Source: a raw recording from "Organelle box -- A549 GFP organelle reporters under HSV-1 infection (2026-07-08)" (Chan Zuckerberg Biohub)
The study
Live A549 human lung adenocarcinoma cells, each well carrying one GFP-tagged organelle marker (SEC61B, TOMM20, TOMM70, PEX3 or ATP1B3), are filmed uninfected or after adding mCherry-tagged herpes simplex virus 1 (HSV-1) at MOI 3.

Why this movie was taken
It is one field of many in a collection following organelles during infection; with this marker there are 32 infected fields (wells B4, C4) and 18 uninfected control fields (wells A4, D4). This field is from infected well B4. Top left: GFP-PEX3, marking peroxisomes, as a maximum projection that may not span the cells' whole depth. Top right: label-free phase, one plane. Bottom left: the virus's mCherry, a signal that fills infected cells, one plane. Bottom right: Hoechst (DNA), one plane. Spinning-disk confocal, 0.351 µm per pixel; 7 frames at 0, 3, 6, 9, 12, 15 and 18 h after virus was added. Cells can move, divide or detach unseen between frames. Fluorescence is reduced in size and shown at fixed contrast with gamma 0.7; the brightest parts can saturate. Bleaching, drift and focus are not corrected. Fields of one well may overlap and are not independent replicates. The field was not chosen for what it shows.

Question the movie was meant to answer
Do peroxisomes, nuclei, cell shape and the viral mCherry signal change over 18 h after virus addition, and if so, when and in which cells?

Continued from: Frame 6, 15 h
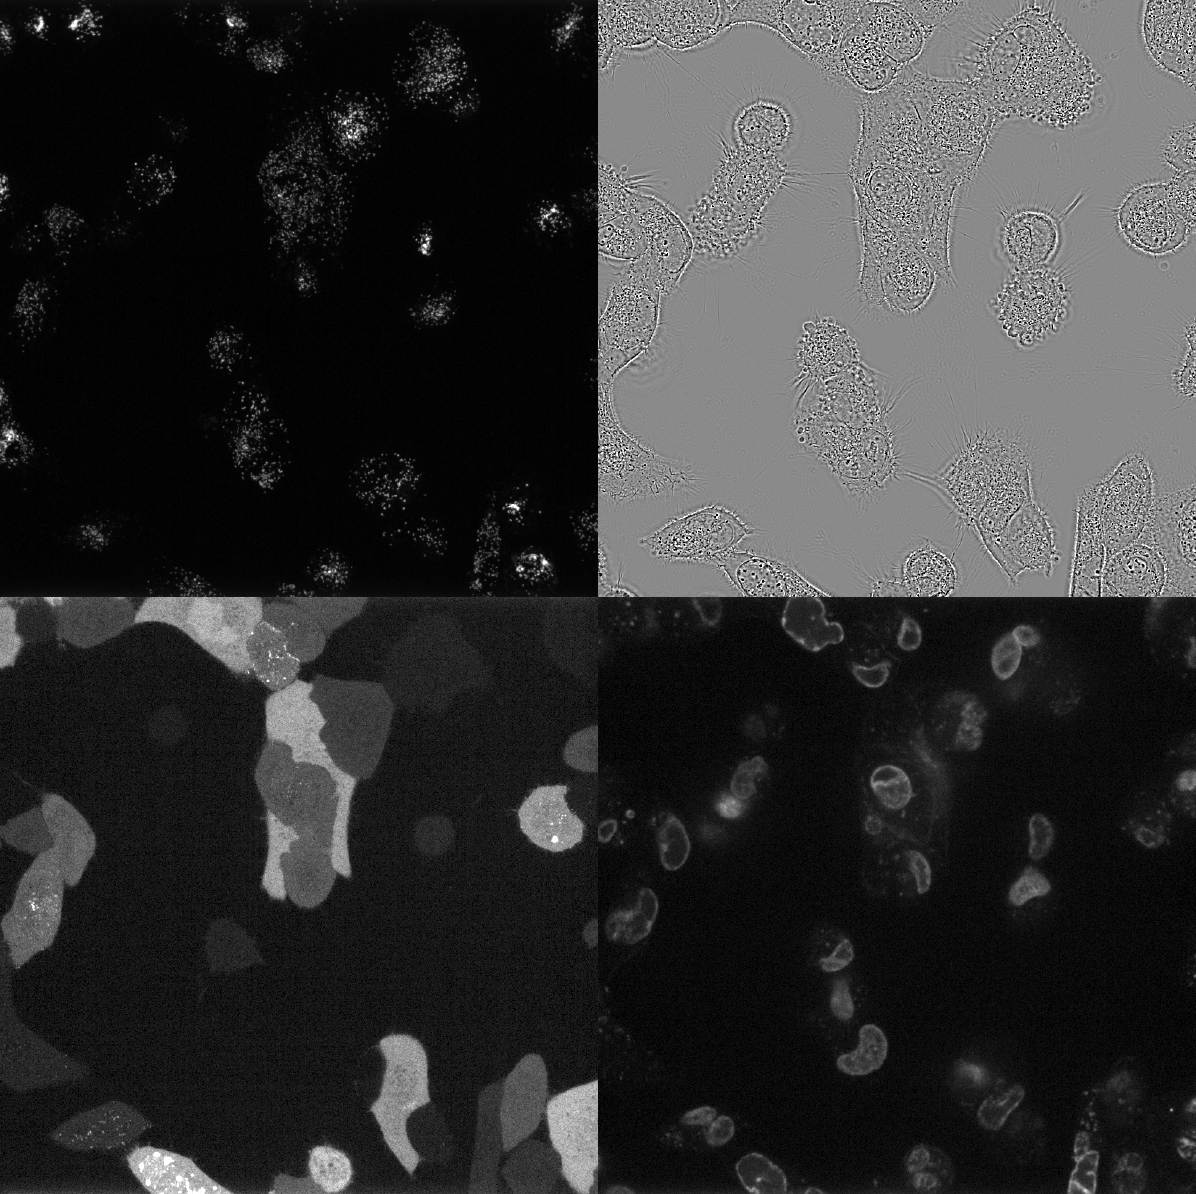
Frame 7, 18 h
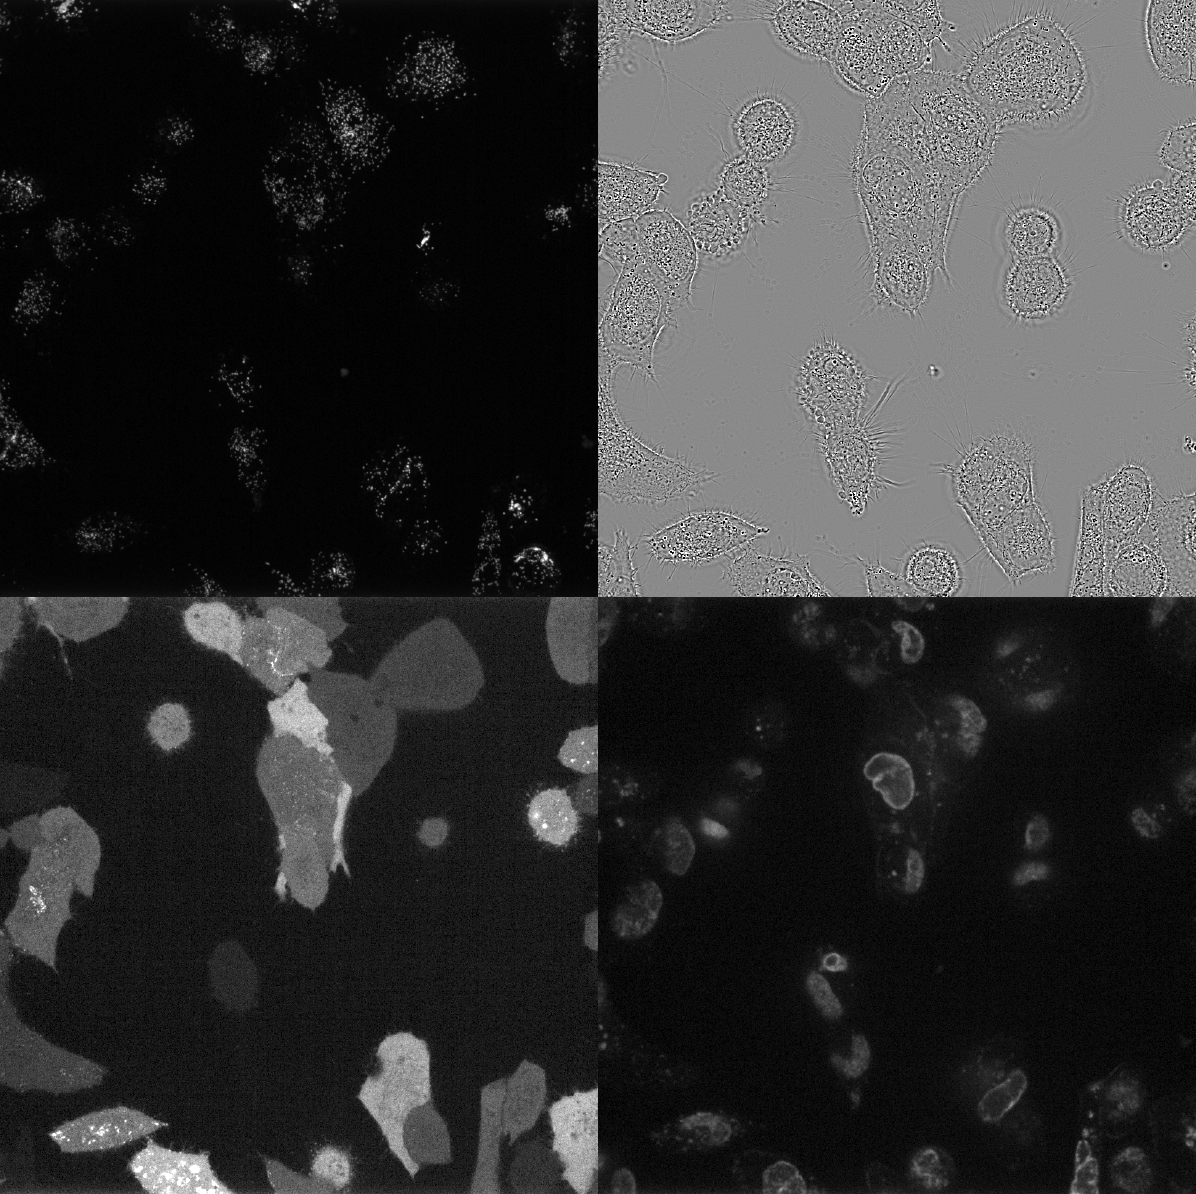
Infection is now late and advanced, and cells are still losing adhesion; only about half of the field is covered, whereas uninfected sheets are nearly closed by this time. The upper-left rounded cell has gone from faint to strongly mCherry-positive in three hours, and the large upper-right cell has become clearly positive while rounding up. Bright mCherry puncta, seen in some positive cells since 9 h, stand out in a spindle-shaped cell at the lower margin that had just turned positive at 15 h, perhaps reporter collecting at assembly or degradation sites.

In the central clump, the brightest domain has retracted into an upper patch and thin side strips around the dimmer one. Their border stays sharp, so these two have not mixed cytoplasm; fusion within either remains unproven. The dimmer domain's main nucleus keeps a DNA-rich rim and dim interior.

About four cells remain mCherry-negative yet rounded or contracted, including the collapsed ball, now less blebby and with fainter peroxisomes. Displacement could explain that: the upper-left ball's peroxisomes almost vanished at 15 h and are back. In the cell beside the central clump, half the PEX3 signal now lies within 6.7 µm of its centre, up from 4.5 µm, with no change in total. The newly brighter round cell right of centre instead condenses its peroxisomes further. Proliferation is still not evident.

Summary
HSV-1 delivers its genome to the nucleus, expresses its genes and builds replication compartments, while the host cell's chromatin, adhesion and organelles rearrange around that process. At 0 h these A549 cells form a proliferating sheet, with peroxisomes mostly gathered beside the nucleus. At 3 h the mitotic figures are gone, apparently after division, and the sheet has spread. Viral mCherry is first clear in one compact cell at 6 h, with about four others at the edge of detection, then in about 13 cells at 9 h, 19 at 12 h and 30, many faint, at 15 h. The staggered onset probably reflects differences in viral dose and cell state. From 9 h, nuclei develop DNA-rich rims and dark interiors, consistent with replication compartments displacing chromatin, and most in-focus nuclei of positive cells look this way at 15 h. Cells start pulling back at 6 h. By 9 h the sheet has broken into clumps, and by 15–18 h many cells are rounded or detached from neighbours. Peroxisomes spread or compact as cells change shape, without evident proliferation.

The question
This movie answers it partly. Viral mCherry clearly changes: it is absent at 0 h, first definite at 6 h, and widespread but unequal at 15–18 h. Nuclei clearly change from 9 h, in cells with at least a trace of mCherry; negative cells and uninfected controls lack dark, rimmed interiors. Cell shape changes from 6 h in positive and negative cells. Cover falls from about 92% of the field at 3 h to 50% at 18 h, and to 67–74% in two other infected fields, while three uninfected fields fill in to 97–100%, so retraction goes with virus addition. Peroxisomes remain mostly discrete puncta. Clusters loosen in some cells, as beside the central clump between 15 and 18 h, but tighten in others. Total PEX3 signal falls by about two thirds (56–62% in the other infected fields), while controls change between −13% and +50%. Single puncta also dim in controls, so bleaching contributes, and rounded cells leave the projection, so number and PEX3 amount per cell remain unresolved.

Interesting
1. Cells round before the reporter shows, but marked chromatin margination does not clearly precede it. An upper-left ball is round and negative at 12 h, faint at 15 h and bright at 18 h, whereas the spindle-shaped cell with marginated chromatin at 9 h already has a trace of mCherry. Adhesion may fail early, making "negative" cells poor internal controls. Confidence is moderate. Staining ICP4 and ICP8 in mCherry-negative cells would test this.

2. Infected neighbours keep distinct mCherry levels. In the central clump, a bright and a dimmer domain, the latter with several nuclei, share a sharp border at 15 and 18 h. The two halves of the dimmer domain differed by about 30% at 12 h and matched at 15 h, so it may be a small syncytium that has not fused with its bright neighbour. The border is certain, fusion is not. Photoactivating a cytoplasmic dye, or blocking gB or gH, would test it.

3. Peroxisomes take opposite paths in infected cells. In the cell beside the central clump they spread, with half the signal within 4.5 µm at 15 h and 6.7 µm at 18 h, while in the round cell right of centre they condense into a tight aggregate as mCherry rises. Shape may matter more than reporter level, with microtubule anchoring at the centrosome kept in some cells and lost in others. Confidence is low, with two cells. Imaging microtubules and measuring peroxisome dispersion against mCherry in 3D would test it.

